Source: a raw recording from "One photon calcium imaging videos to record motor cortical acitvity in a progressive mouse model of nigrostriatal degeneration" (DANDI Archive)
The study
The authors record motor cortical activity in MitoPark mice, which gradually lose nigrostriatal dopamine neurons, and in control mice, repeatedly at several ages, to ask how cortical activity and skilled movement relate to declining striatal dopamine.

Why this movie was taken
It is one of many recordings in this longitudinal collection and was not chosen for what it shows, so it may be uneventful. MitoPark mouse ncb1903, 14-week age point, moves freely in a reach-to-grasp session; no reach times are given. Virally delivered CaMKII-GCaMP6f brightens as calcium rises when a neuron fires. Primary motor cortex (M1), listed as layer 5 intratelencephalic neurons, is seen from the side through a prism lens with a head-mounted one-photon microscope. Left: fluorescence, with out-of-focus glow; any blood vessels look dark. Right: same field, local dF/F minus its 25 px blur, zeroed at each pixel's 25th percentile, -0.2% (black) to +3.0% (white). This removes field-wide changes; vessel edges can also show with motion or width changes. Recorded at 20 Hz, 7 raw frames averaged per frame (about 0.35 s); 171 frames, 0 to 59.45 s, an excerpt (raw frames 4629-5825 of 24239). No motion or bleaching correction. Scale not recorded; view may be rotated or mirrored.

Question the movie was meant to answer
Which places in the M1 field change in calcium signal during this minute, when, and do any change together?

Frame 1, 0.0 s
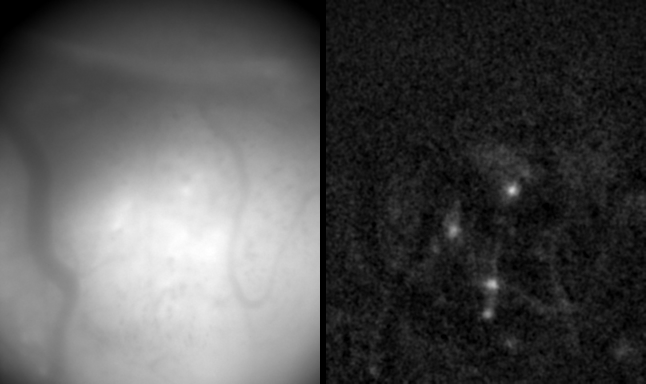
This field holds excitatory neurons of primary motor cortex. Pyramidal cells here, listed as layer 5 intratelencephalic, normally integrate cortical and thalamic input and project within cortex and to striatum, where dopamine modulates their synapses. In MitoPark mice, dopamine neurons lose mitochondrial function and degenerate over weeks to months, so 14 weeks probably falls within progressive decline; this field cannot show dopamine itself. When a neuron fires, calcium enters through voltage-gated channels and GCaMP6f brightens, then fades over a few tenths of a second or longer, so each frame reports recent spiking rather than single spikes. The recording asks which cells become active, and whether any do so together.

At the outset activity is sparse: about four compact, probably somatic sites stand above their own baselines while most of the field is quiet. Two of them lie close together, joined by a faint band, and a thin process continues beyond one, perhaps an apical dendrite; they may be two cells along a shared axis or parts of one. Another site tapers in the same direction. These events were already under way, so their onsets are unknown. A wide vessel and a thin looping one shadow the strong diffuse glow, which comes from labelled tissue out of focus and does not by itself indicate firing.

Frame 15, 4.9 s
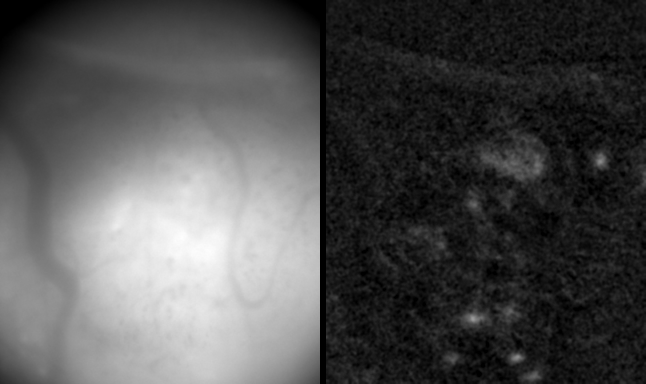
Activity passes from one sparse set of neurons to another, with no sign of the whole population firing together. The initially active cells decay over about two seconds, consistent with spiking slowing or stopping while calcium is cleared and GCaMP6f unbinds it. In the closely spaced pair, one member brightens at 0.7 s as the other dims, so they are more likely two cells, or at least separately active compartments, than one uniformly active neuron.

After a weak lull near 2.4 s, a cell beside the looping vessel and another far below it rise from about 3.1 s and are strong together at 4.2 s. Two neighbouring sites toward the wide vessel also light up then but largely fade by 4.9 s, while further sites appear at the lower end. This overlap could reflect shared input or chance. A broad hazy patch strengthens too, probably out-of-focus cells or neuropil. The faint band along the upper tissue border may be slight motion rather than firing.

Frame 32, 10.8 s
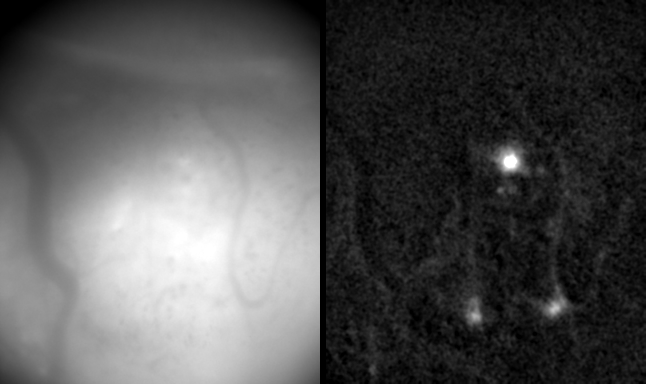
Three neurons now dominate the field, and they join in turn rather than firing as one burst. The first emerges within the hazy patch from about 5 s, reaches the display ceiling by 7.7 s and stays there to 10.8 s. GCaMP6f would normally fade sooner after a brief burst, so this cell is probably still spiking; the raw fluorescence, which is not saturated there, dips near 9.5 s and climbs again to 10.5 s, so its firing probably came in at least two bouts. A deeper cell by the base of the looping vessel builds from about 7.0 to 8.7 s. A second deep cell is strong by 9.8 s, at the same place that was active at 4.9 s, so it is probably the same neuron firing again. Their overlap could reflect shared, lasting input, but the staggered onsets argue against a single common trigger.

A straight process extends from the second deep cell toward the upper tissue border, clearest at 9.1-9.8 s when vessel edges are weak, so it is probably the cell's apical dendrite carrying calcium. The line above the first deep cell is less certain: it runs along the looping vessel, and the wide vessel's edge also shows at 10.8 s, suggesting slight motion or a width change.

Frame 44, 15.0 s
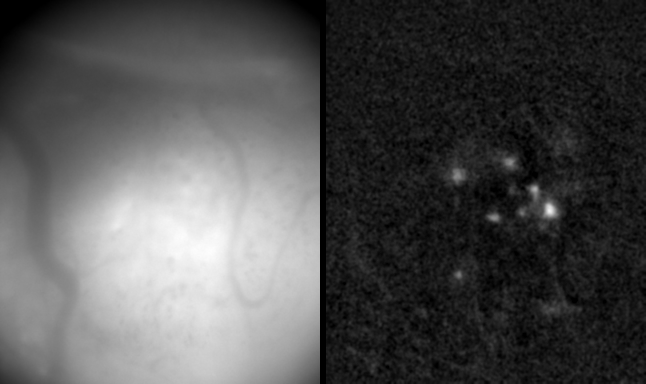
The trio breaks up as its members fall silent at different rates, and activity moves to a mid-depth group beside the looping vessel. The second deep cell is nearly gone by 12.2 s, while the long-active upper neuron dims gradually and is still visible at 15.0 s. That is slower than GCaMP6f's own decay, so its firing probably tapers rather than stops.

One cell beside the vessel emerges at 11.5 s and peaks with a close neighbour at 12.9 s. It weakens, then brightens again at 15.0 s without that neighbour, so the two are not locked together. Several other compact sites appear between 14.3 and 15.0 s. This is the nearest thing so far to joint recruitment, perhaps by shared input, though slight movement could alter contrast.

The process above the deep cell by the loop is probably vessel edge, not dendrite: it follows the vessel, and both limbs show at 14.3 s.

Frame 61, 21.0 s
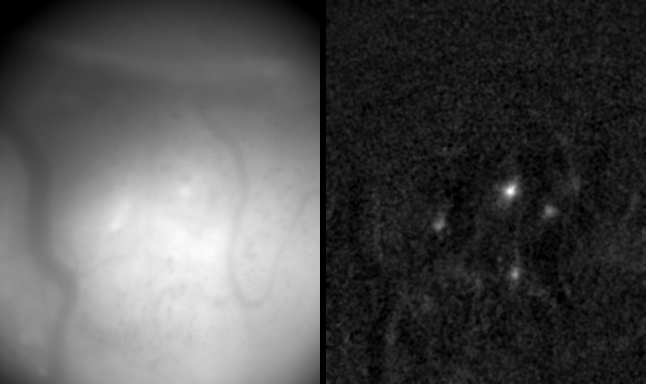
The brief joint activity of the mid-depth group falls apart, leaving one neuron in sustained firing while others take over around it. The cell beside the looping vessel stays intense from 15.0 to 18.9 s, longer than one brief burst would explain, so it probably keeps spiking before easing off by 21.0 s. Most of its former companions fade by 17.1 s, so any input they shared did not hold them together.

A neuron toward the wide vessel and another at the far margin are both strong at 18.2 to 18.9 s and weaker by 19.9 s, the closest match here, though one episode cannot separate shared input from chance. The first is elongated, perhaps a soma with its proximal dendrite or two overlapping cells. A central neuron instead builds gradually from 17.1 s and is still strong at 21.0 s as the others decline. A deeper cell has just appeared, with a faint process above it that may be its apical dendrite.

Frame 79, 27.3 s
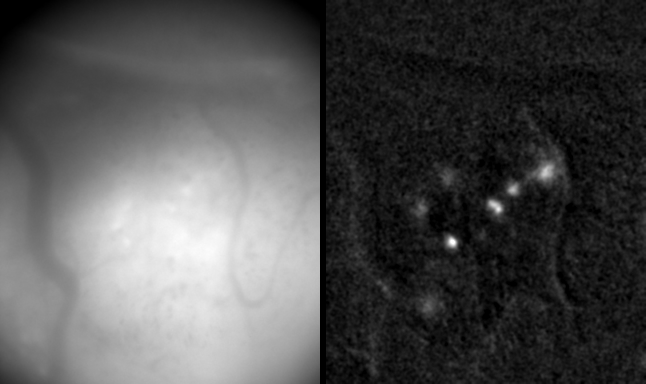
Sustained firing in one neuron gives way to near-joint recruitment of several. The central neuron strengthens to 22.0-23.1 s, then declines to a dim signal by 26.2 s, so its spiking probably tapers over seconds. Around it firing is brief: the deeper cell seen at 21.0 s is nearly gone a second later, and a cell by the far limb of the looping vessel is strong at 22.0 s but mostly faded by 23.1 s, as a short burst would produce.

Between 25.2 and 26.2 s a compact neuron, a nearby elongated site and a hazier upper site all brighten. Vessel edges are faint at 26.2 s, so motion is an unlikely cause; shared input is plausible, though one episode cannot exclude chance. By 27.3 s the upper site weakens while the elongated one resolves into two lobes, perhaps adjacent cells. A cell beside the looping vessel joins later, rising from 26.6 s and already clear at 26.9 s while the tissue is still, so this is a real calcium rise that began before vessel edges reappear at 27.3 s. The diagonal row they form with the central neuron is not evidence of connection.

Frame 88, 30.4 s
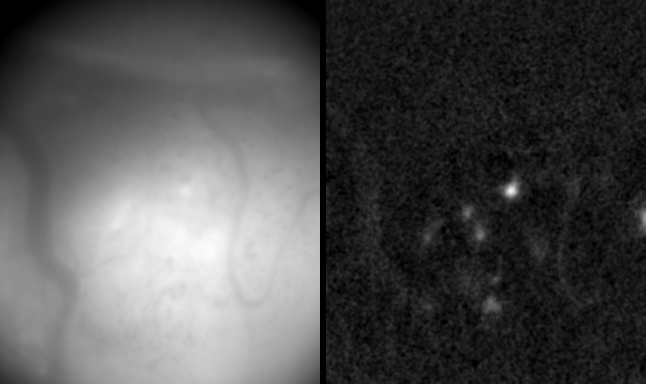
The nearly joint recruitment dissolves as its members fall silent at different rates, while one neuron regains strength. The compact neuron fades to a trace by 29.4 s and the two-lobed site goes with it. Their neighbour in the row, the central neuron of earlier notes by its position, stays active and becomes the strongest cell by 30.1-30.4 s. GCaMP6f decay alone cannot produce that rise, so this cell has probably resumed or increased spiking; any shared input did not hold the group together.

The cell beside the looping vessel fades smoothly once the tissue displacement is allowed for, losing half its signal in about a second from 27.6 s. Its decline is therefore a real fall in calcium, as after a burst, rather than vessel-edge contrast disappearing.

Elsewhere recruitment is staggered: a cell at the far margin is bright by 28.0 s and remains active, one below the row peaks near 29.0 s, and deeper cells appear in turn. Two sites near that cell brighten only late. No population-wide event is visible.

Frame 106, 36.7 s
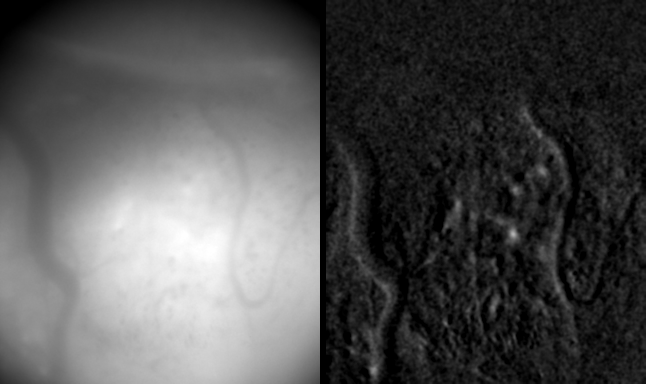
A deep neuron fires strongly, and its calcium signal extends into what is probably its apical dendrite. It is dim at 30.4 s, intense by 31.5-32.5 s, then declines but is still active at 35.7 s, so spiking probably tapers. A straight process runs from it toward the upper tissue border. Unlike the vessel-like line noted earlier, it is clear at 32.5 s when vessel edges are weak; the small spot above the cell at 30.4 s may already belong to it.

The central neuron overlaps with it but started earlier. An adjacent site above makes it look elongated at 33.6 s, perhaps a second cell, and both fade by 35.7 s. The cell beside the looping vessel that dominated from 15 to 19 s brightens again briefly at 34.0-34.3 s. The far-margin cell has largely subsided by 35.7 s, and a cell near the deep one is bright only at 34.6 s, as after a short burst.

At 36.7 s paired bright and dark vessel edges show the tissue shifting sideways by a small fraction of a soma's width, perhaps as the mouse moves. The deep cell is hard to see there but had already been fading for seconds. Of the three compact spots left, two were bright before the shift, one of them the central neuron, while one below it is newly rising. The fine deep texture is motion, not recruitment.

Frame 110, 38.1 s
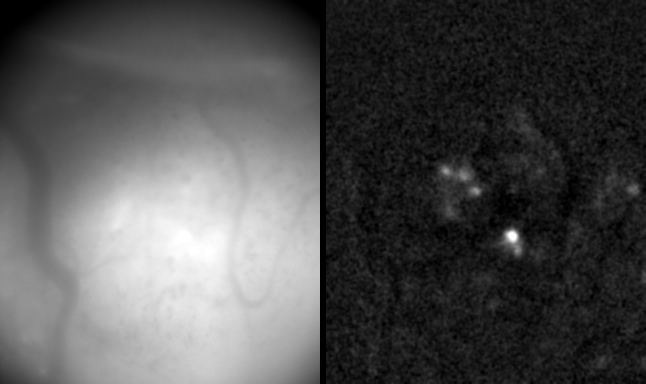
Several neurons are recruited almost together while the tissue is still displaced. One cell, well below the central neuron of earlier notes and distinct from it, has been rising since 36.7 s and is strong at 37.1 s; this lower central cell strengthens again at 37.8 s. In that same step a lobe appears just below it, and three sites light up together nearer the wide vessel. The tissue is then about as far out of place as a moment earlier, so the shift itself cannot have created them, and all persist at 38.1 s, when vessel edges have almost vanished: these are very probably calcium signals. A hazier site below the trio and a cell beyond the looping vessel are also evident by then.

Onsets within one frame fit shared input better than the earlier staggered sequences, though a single episode cannot exclude chance. If the shift came from the mouse moving, which began about a second before, the input could be movement-related; that is a guess without behaviour.

The deep cell has faded steadily to a trace in the realigned tissue. The two sites seen near the looping vessel at 36.7 s, one of them the central neuron, also fade smoothly from a level reached before the shift, so they were real activity dying away.

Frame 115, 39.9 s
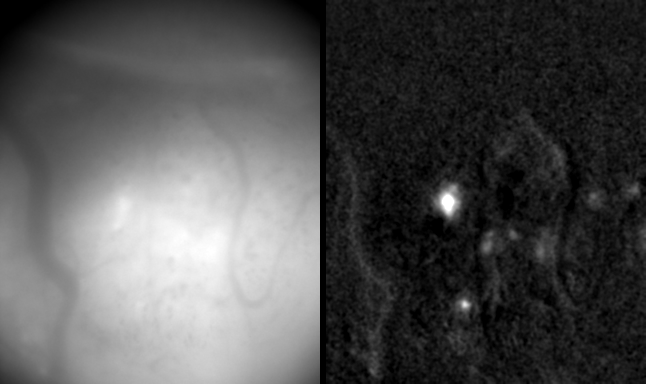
The group recruited at 37.8 s breaks up, and one site toward the wide vessel takes over with strong, lasting activity. The trio dims almost together by 38.5 s, as after short bursts; their shared onset and offset modestly strengthen the case for common input, though the tissue had only just settled. The lower central cell outlasts them, fading stepwise to a weak signal by 39.9 s, so its spiking probably tapers.

Where the hazy site lay below the trio, an elongated, two-part signal rises from 38.5 s, reaches the display ceiling by 38.8 s and stays there. It also brightens in the raw fluorescence, supporting a real calcium rise. The upper part weakens while the lower stays strong, so it may be a second cell or a proximal dendrite.

A compact deep neuron joins at 39.5 s and strengthens by 39.9 s. Hazy sites flanking the lower central cell appear only at 39.9 s, as vessel edges sharpen, so motion may contribute.

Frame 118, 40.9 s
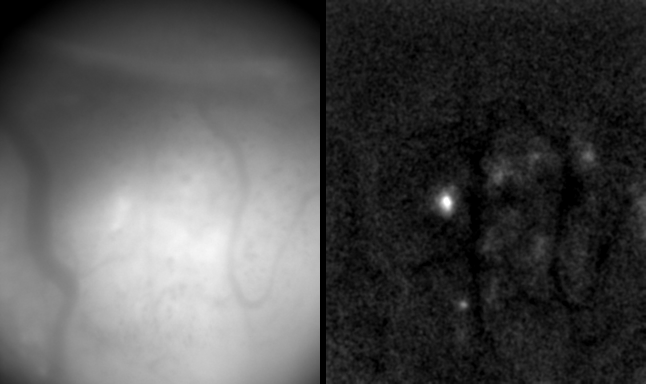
One neuron keeps firing while its companions fall silent and weaker activity emerges higher in the tissue. The cell toward the wide vessel still reaches the display ceiling at 40.9 s, but its signal has shrunk by about a third since 39.9 s, so its calcium is falling. Its upper part weakens too. The compact deep neuron fades steadily, consistent with a short burst ending and calcium being cleared.

The hazy sites flanking the lower central cell outlast the bright edge of the wide vessel, which is gone by 40.6 s, so they probably include real calcium signal as well as motion. Both are faint by 40.9 s.

A compact site beyond the near limb of the looping vessel appears by 40.6 s and strengthens, joined by a diffuse patch on the other side of that limb. Shared input is possible, but the thin vessels turn dark along their length at the same time, and the diffuse glow drops by about 3-4% across the whole field within a second. More blood in the tissue, absorbing light, would do both; a focus shift or a change in illumination could contribute. Brighter surrounding glow is therefore not the cause, and the diffuse patch remains uncertain.

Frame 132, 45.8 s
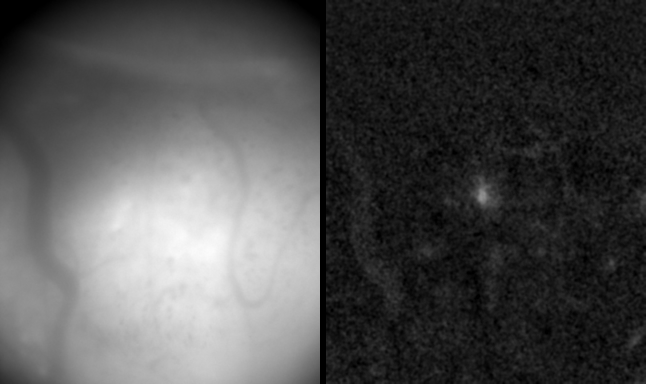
The network moves from a lasting response toward the wide vessel to deep firing, and then to brief activity elsewhere. The wide-vessel cell declines over two to three seconds, so its firing probably tapers. At 41.6 s the uncertain upper patch resolves into two compact sites, active alongside the one beyond the looping vessel as that vessel's dark outline fades, which supports real calcium signals. One of the two is bright again at 43.4 s without the other two, so the three are not locked together.

The deep signal appears by 41.6 s, is strongest at 42.0-42.3 s, and is only weak by 44.1 s. It has two parts: the upper starts first and is still strong at 43.0 s when the lower has halved, so they are probably two neighbouring cells rather than one soma and its dendrite. The upper part also lies where one of the close pair fired at the outset. A process above it, clearest at 42.0-42.3 s, is probably an apical dendrite.

A cell near the vessel's far limb is bright at 44.1-44.4 s, persists through tissue motion at 45.1 s, then fades. It sits at the place that burst at 22.0 s, so probably the same neuron is re-recruited. Once most motion edges clear, a mid-field neuron with a hazy surround is the main active site at 45.8 s, probably newly recruited.

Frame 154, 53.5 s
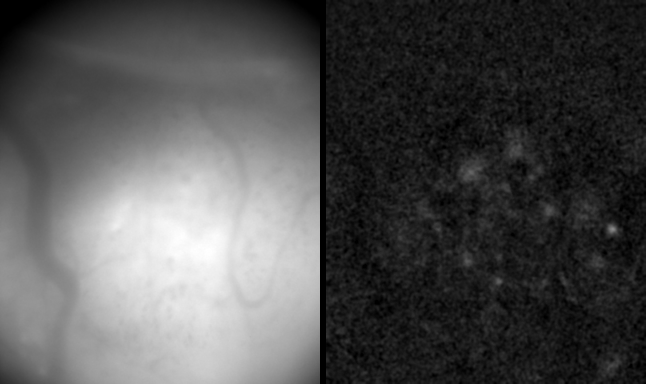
Activity moves between two neighbouring cells on the wide-vessel side, then to a cell by the looping vessel's far limb, and ends as weak activity spread over many sites. The mid-field neuron is silent by 47.2 s, as after a short burst. A cell beyond the far limb rises at 46.5 s, and a compact cell nearer the wide vessel follows about half a second later, at the place that flashed at 4.2 s. They overlap at 47.2 s and fade by 48.3 s; the stagger weakens the case for one common trigger.

At 48.3 s a second lobe appears beside the wide-vessel cell, and by 48.6 s the peak has moved about one soma width to it, with the tissue still, so a close neighbour has taken over. This neuron reaches the display ceiling and stays bright to 49.7 s. From 48.6 to 49.3 s a thin, straight process runs from it toward the upper tissue border, in still tissue and away from the vessels, and is therefore very probably its apical dendrite filling with calcium. Haze below it may be another cell or a basal dendrite.

Tissue motion dominates at 51.1 s, so new fine texture then is not recruitment, but an upper site persists at 52.1 s and is probably real. The far-limb cell is intense at 52.1 s and weaker by 53.5 s. By then several faint sites are active with little vessel edge, suggesting broad but weak co-activation, not a population burst.

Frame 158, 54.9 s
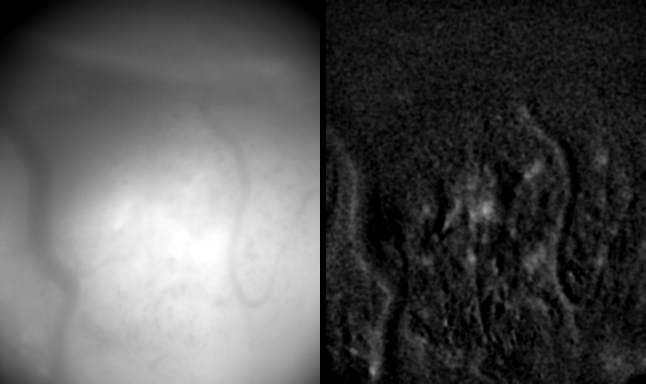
The weak, widespread activity sharpens briefly into near-joint recruitment of two separated neurons, before tissue motion obscures the field. One cell on the near side of the looping vessel and another toward the wide vessel both brighten by 53.9 s, when vessel edges are still faint, so these are probably real calcium rises. The first strengthens at 54.2 s and is weaker by 54.6 s, while the second is already fading at 54.2 s. Their similar onset could reflect shared input, but their different decays suggest that spiking lasted longer in one, and one episode cannot exclude chance.

Two small mid-field sites persist at lower intensity through 54.6 s, and the far-limb cell dims steadily, consistent with its firing subsiding.

Vessel edges grow from 54.2 s and dominate at 54.9 s, so the tissue is shifting. A central site builds from haze at 54.6 s to a compact signal at 54.9 s and may be a newly active neuron; the patch beside the near limb is less certain, and the streaky deep texture is not recruitment.

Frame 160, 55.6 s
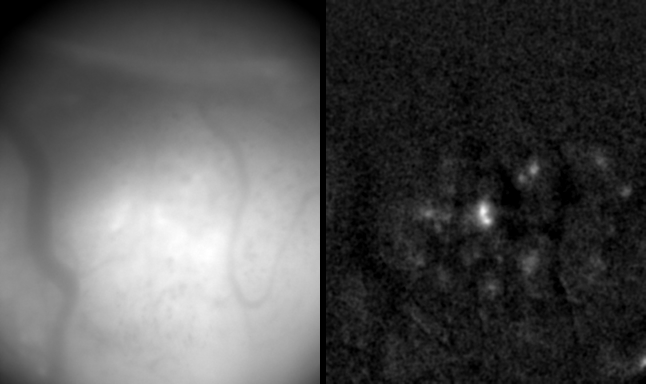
The newly active central cell, which is not the central neuron that fired around 17-36 s, is probably genuinely active, and it strengthens as the tissue settles. Its signal survives when the vessel edges almost vanish at 55.3 s, then brightens further and resolves into two touching lobes by 55.6 s. These could be two adjacent cells or a soma with its proximal dendrite. Settling or a small focus change could have made the lobes visible, so the split need not mean a second cell has just started firing.

Several weaker sites are active alongside it. The elongated signal on the near side of the looping vessel separates into two spots, and the patch lower along that limb, doubtful at 54.9 s, persists, so it probably includes real calcium signal. Two cells across that limb are clearest at 55.3 s and already dimmer at 55.6 s, while a deeper site emerges only then. At the extreme deep corner of the field another site builds to 55.6 s, cut off by the edge of the view. This staggered overlap could reflect shared input or chance. The streaky deep texture disappears with the vessel edges, confirming that it was motion.

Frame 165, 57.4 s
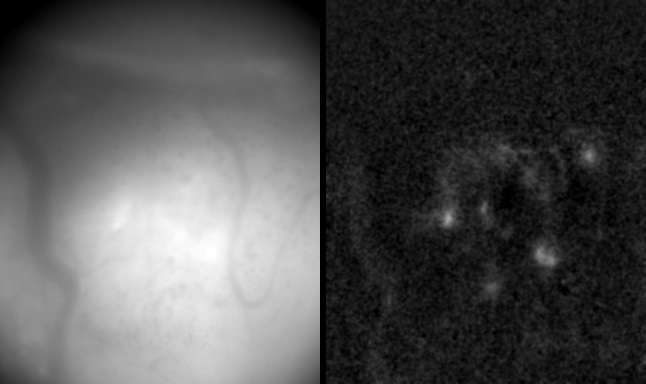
Activity passes from the newly active central cell to a separated set recruited in steps. The central signal falls sharply by 56.0 s, then its upper part lingers and is still faint at 57.4 s, so spiking probably slows rather than stops at once. A compact site below it appears at 56.3 s and is almost gone by 57.0 s, as after a short burst. Vessel edges are visible meanwhile, but the tissue is out of place by far less than the width of this spot and the signal remains once that is allowed for, so it is probably a real calcium rise.

A cell on the near side of the looping vessel and a weaker one across that limb emerge at 56.7 s and strengthen by 57.0 s, as vessel edges fade, supporting real calcium rises. A neuron toward the wide vessel follows, faint at 57.0 s and bright at 57.4 s, when a deeper site also returns. These three lie beside, not on, the sites active at 55.6 s, so they are probably neighbouring cells; the one across the limb lies where a compact site was active at 40.6-42 s. Their overlap could reflect shared input, but the staggered onsets argue against one common trigger.

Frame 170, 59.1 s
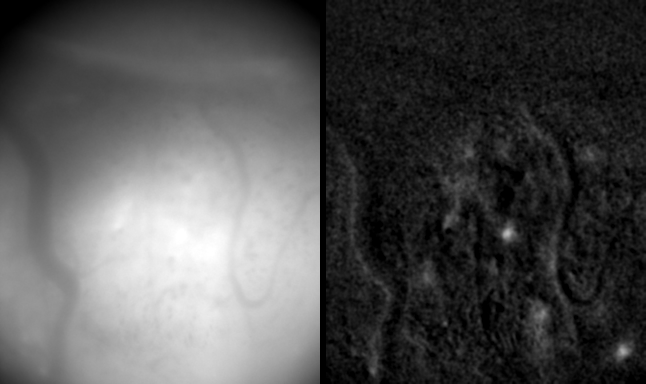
The separated set recruited at 57.4 s falls silent within about a second, and two other neurons take over. The cell on the near side of the looping vessel is already dimming at 57.7 s, while the wide-vessel and across-limb cells weaken from 58.1 s, so these bursts end as unevenly as they began.

A compact mid-field neuron goes from a trace at 57.7 s to strong at 58.1 s, dims by 58.8 s and brightens again at 59.1 s, which suggests two bouts of spiking. The tissue is out of place by the same small amount at 58.8 and 59.1 s, so the second rise is not motion, and it also shows in the raw fluorescence. The cell lies where the compact site flashed at 56.3 s, so the same neuron has probably fired in several short bouts.

A deep neuron below the loop, at the field margin, is faint at 58.1 s and strong by 58.8-59.1 s. Its trace precedes the strongest motion, so it is probably real. A hazy elongated site near the loop's base is less certain, though faint haze lay there earlier. Paired bright and dark vessel edges show the tissue shifting sideways, so the fine deep texture is not recruitment.

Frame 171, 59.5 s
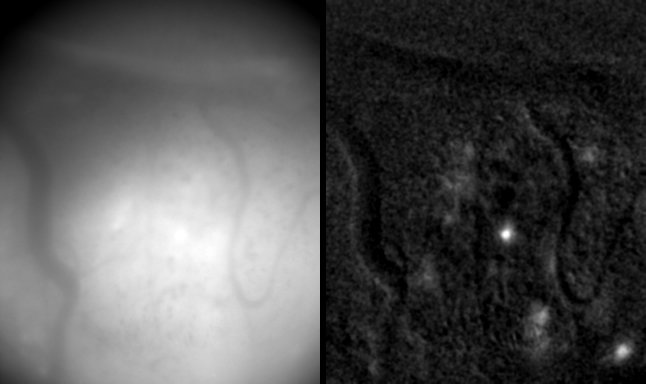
The mid-field neuron is still firing as the excerpt ends: its calcium rises further, reaching the display ceiling as a compact, probably somatic spot that also stands out more clearly in the raw fluorescence. GCaMP6f decay cannot produce that rise, so the renewed spiking suggested at 59.1 s is now better supported. The deep neuron at the field margin brightens further too, by roughly a third, so both cells are probably still spiking; one shared rise cannot separate common input from chance.

The hazy site near the loop's base persists and looks slightly more defined as the bright vessel edges weaken, so it probably includes real calcium signal, from out-of-focus cells or neuropil. Vessels and the upper tissue border still appear dark, so the tissue has not fully settled and fainter sites remain uncertain.

Across this minute, small, changing sets of neurons took turns, with occasional near-joint recruitment but no visible population-wide burst; field-wide changes would be hidden by the background subtraction.

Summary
Pyramidal neurons of M1 turn synaptic input into spikes. Calcium enters with each spike, so GCaMP6f reports recent firing, blurred over a few tenths of a second or longer. Here activity was sparse and kept changing hands. About four sites were active at 0 s, and a staggered trio dominated from 7 to 11 s. A mid-depth group followed near 15 s. A central neuron, active from about 17 to 36 s, peaked near 23 s and brightened again near 30 and 33.6 s without fully switching off. Several cells brightened within about a second at 25-26 s, and a deep neuron, probably with its apical dendrite, fired at 31-36 s. The tightest recruitment came at 37.8 s, then a neuron toward the wide vessel stayed strong at 39-41 s. Deep cells fired at 42 s, and at 48.6-49.3 s a cell on the wide-vessel side lit up with a probable apical dendrite. Later activity was scattered and partly hidden by tissue motion, ending with a mid-field and a deep neuron, both still rising at 59.5 s. In other work on MitoPark mice striatal tyrosine hydroxylase is already markedly reduced by 12 weeks [PMC6940785], but what that loss does to these cells cannot be read here; sparse, changing activity also appears in control clips.

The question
Partly answered. Compact, probably somatic sites changed across the middle and deep field, while the zone near the upper tissue border stayed largely quiet. Clear examples are at 0.0, 21.0, 39.9 and 59.5 s. Several sites brightened together, best at 37.8 s, when three near the wide vessel rose in one step, together with a lobe beside an already active cell below the central neuron, and then dimmed almost together by 38.5 s. Weaker cases came at 18-19, 25-26 and 53.9 s. Each happened once. Among the clearly visible sites, near-simultaneous onsets were no more frequent than chance would give for cells firing independently; an excess appeared only when faint sites were included, mostly around tissue shifts. Shared input is therefore possible but not shown. Motion, as at 36.7 and 54.9 s, hides weak sites; background subtraction would hide field-wide events. No reach times are available to link activity to movement.

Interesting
1. Some sites recur. The central neuron at 21.0 s lies where a site was active at 0.0 s, a deep cell at 9.8 s where one was at 4.9 s, a far-limb cell at 44 s where one was at 22 s, and the cell beside the loop that fired at 15-19 s again at 34 s. Positions agree to a small fraction of a soma's width, so these are probably the same neurons re-recruited after seconds of silence; overlapping cells along the line of sight remain possible. Cell extraction over the full session would test it.

2. The diffuse glow fell by about 3-4% across the whole field between 39.9 and 41 s, while thin vessels darkened, and recovered over several seconds. More blood absorbing light is a plausible cause, perhaps following the strong activity at 38-40 s, but a focus or illumination change could do the same. Confidence is low. A calcium-independent fluorophore or a second wavelength would separate these.

3. The 37.8 s recruitment came about a second after a tissue shift began, while the tissue was still displaced. The sites survived its return, so motion did not create them, but the input could have been movement-related. Confidence is low. Aligning registered traces to video or accelerometer data across many shifts would test this; age-matched controls would show whether MitoPark differs.

